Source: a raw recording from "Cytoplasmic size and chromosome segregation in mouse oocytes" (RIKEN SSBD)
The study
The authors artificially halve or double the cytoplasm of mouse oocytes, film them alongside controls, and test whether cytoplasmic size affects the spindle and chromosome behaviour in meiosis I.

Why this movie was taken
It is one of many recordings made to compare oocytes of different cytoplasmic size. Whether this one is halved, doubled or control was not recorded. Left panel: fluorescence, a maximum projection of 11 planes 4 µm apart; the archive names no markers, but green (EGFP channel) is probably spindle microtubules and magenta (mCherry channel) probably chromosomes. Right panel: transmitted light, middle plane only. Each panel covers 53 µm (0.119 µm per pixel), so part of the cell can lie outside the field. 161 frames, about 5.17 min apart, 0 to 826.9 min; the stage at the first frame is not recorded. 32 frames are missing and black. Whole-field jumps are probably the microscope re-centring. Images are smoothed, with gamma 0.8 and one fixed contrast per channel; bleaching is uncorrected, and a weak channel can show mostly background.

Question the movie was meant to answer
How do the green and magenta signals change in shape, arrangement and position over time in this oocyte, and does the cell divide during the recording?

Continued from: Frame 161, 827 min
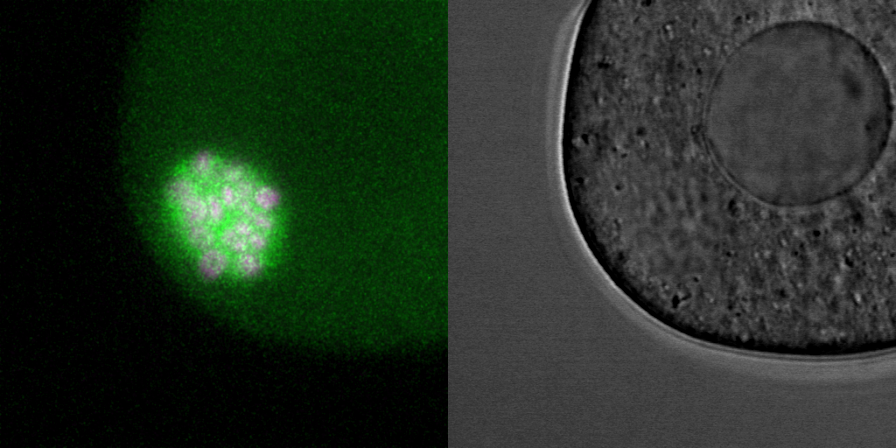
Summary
In meiosis I, the oocyte dissolves its nucleus, builds an acentriolar spindle and aligns paired homologues before anaphase. Here the germinal vesicle, present at 0 min, was gone by 10 min. Presumed microtubules grew from a focus beside the chromatin, surrounded the chromosomes by 26 min and formed a ball by 41 min. Condensed bivalents ringed this ball at 67–119 min, resembling a prometaphase belt. From 129 to 181 min the array elongated to about 28 µm without narrowing, while the chromosomes drifted toward the cortex. A broad-ended, roughly 24 µm spindle held a nearly complete plate by 284 min and a tight one by 310–336 min. CDK1, RanGTP and motors probably drove these steps, but none was tested. The plate appeared to open from about 382 min, then tightened again by 537–574 min. From 589 min it stayed open, and by 827 min the spindle looked turned well toward end-on. No anaphase was seen about 13.6 h after envelope breakdown, probably because APC/C stayed restrained.

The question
The movie answers the question largely. It clearly shows the tubulin-like signal changing from a focus (0 min) to a ball (41 min), a mass inside a chromosome ring (119 min) and a bipolar spindle (181–336 min). The chromosome-like signal changes from perinucleolar chromatin to separate bivalents and a plate (336 and 537 min). The chromosomes' centre moves from about 20 µm from the nearest cortex (41 min) to 12 µm (284 min) and 10 µm (827 min). This is a broadside approach, not pole-first, and rolling of the oocyte could account for part of it. I saw no homologue separation, cleavage or polar body, and all bivalents still share one spindle-like array at 827 min, so the oocyte very probably did not divide. Two other oocytes filmed for this figure at the same interval did divide, by about 6 and 9.4 h of recording, so the filming itself does not always block anaphase. Projection leaves late tilt versus misalignment unresolved, and the unrecorded size class prevents any conclusion about cytoplasmic volume, although a diameter near 58 µm would suit a halved oocyte.

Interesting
1. The spindle repeatedly changes its angle. Much of the slow in-plane turning is shared with the droplet (284–367 and 429–537 min), so the whole oocyte probably rolls. The quick swing of nearly 30° at 388–429 min is mostly not shared and comes with apparent tipping in depth, so the spindle may then move within the cytoplasm through weak anchoring, actin forces or flow. Rolling is fairly certain, independent spindle rotation only moderately so. Test: reconstruct the z-stacks in 3D, label actin and perturb formin-2 or myosin.

2. Bivalents often lie at the spindle's rim, one protruding beyond the microtubules (336 min). In other mouse oocytes, biorientation at the outer equator needs more kinesin-5 than at the inner, and partly bipolar spindles delay or block anaphase [PMC12457643]. Such edge positions could therefore sustain checkpoint signalling here. The position is clear, but a link to the failed anaphase is speculative. Test: track kinetochores with Mad1 or Mad2 and securin, then inhibit Mps1; anaphase would support checkpoint restraint, whereas continued arrest would suggest another block.

3. The clear sphere measures about 18 µm across at 109–119 min, 19 µm at 284–574 min, 20.5 µm at 780 min and 22 µm at 827 min. Its outline is sharp at the start and end of this series, so a swelling vacuole, perhaps a sign of stress, is moderately supported; an oil droplet cut at different depths is the alternative. Test: record transmitted-light z-stacks with lipid and membrane dyes, and compare division in oocytes lacking spheres.

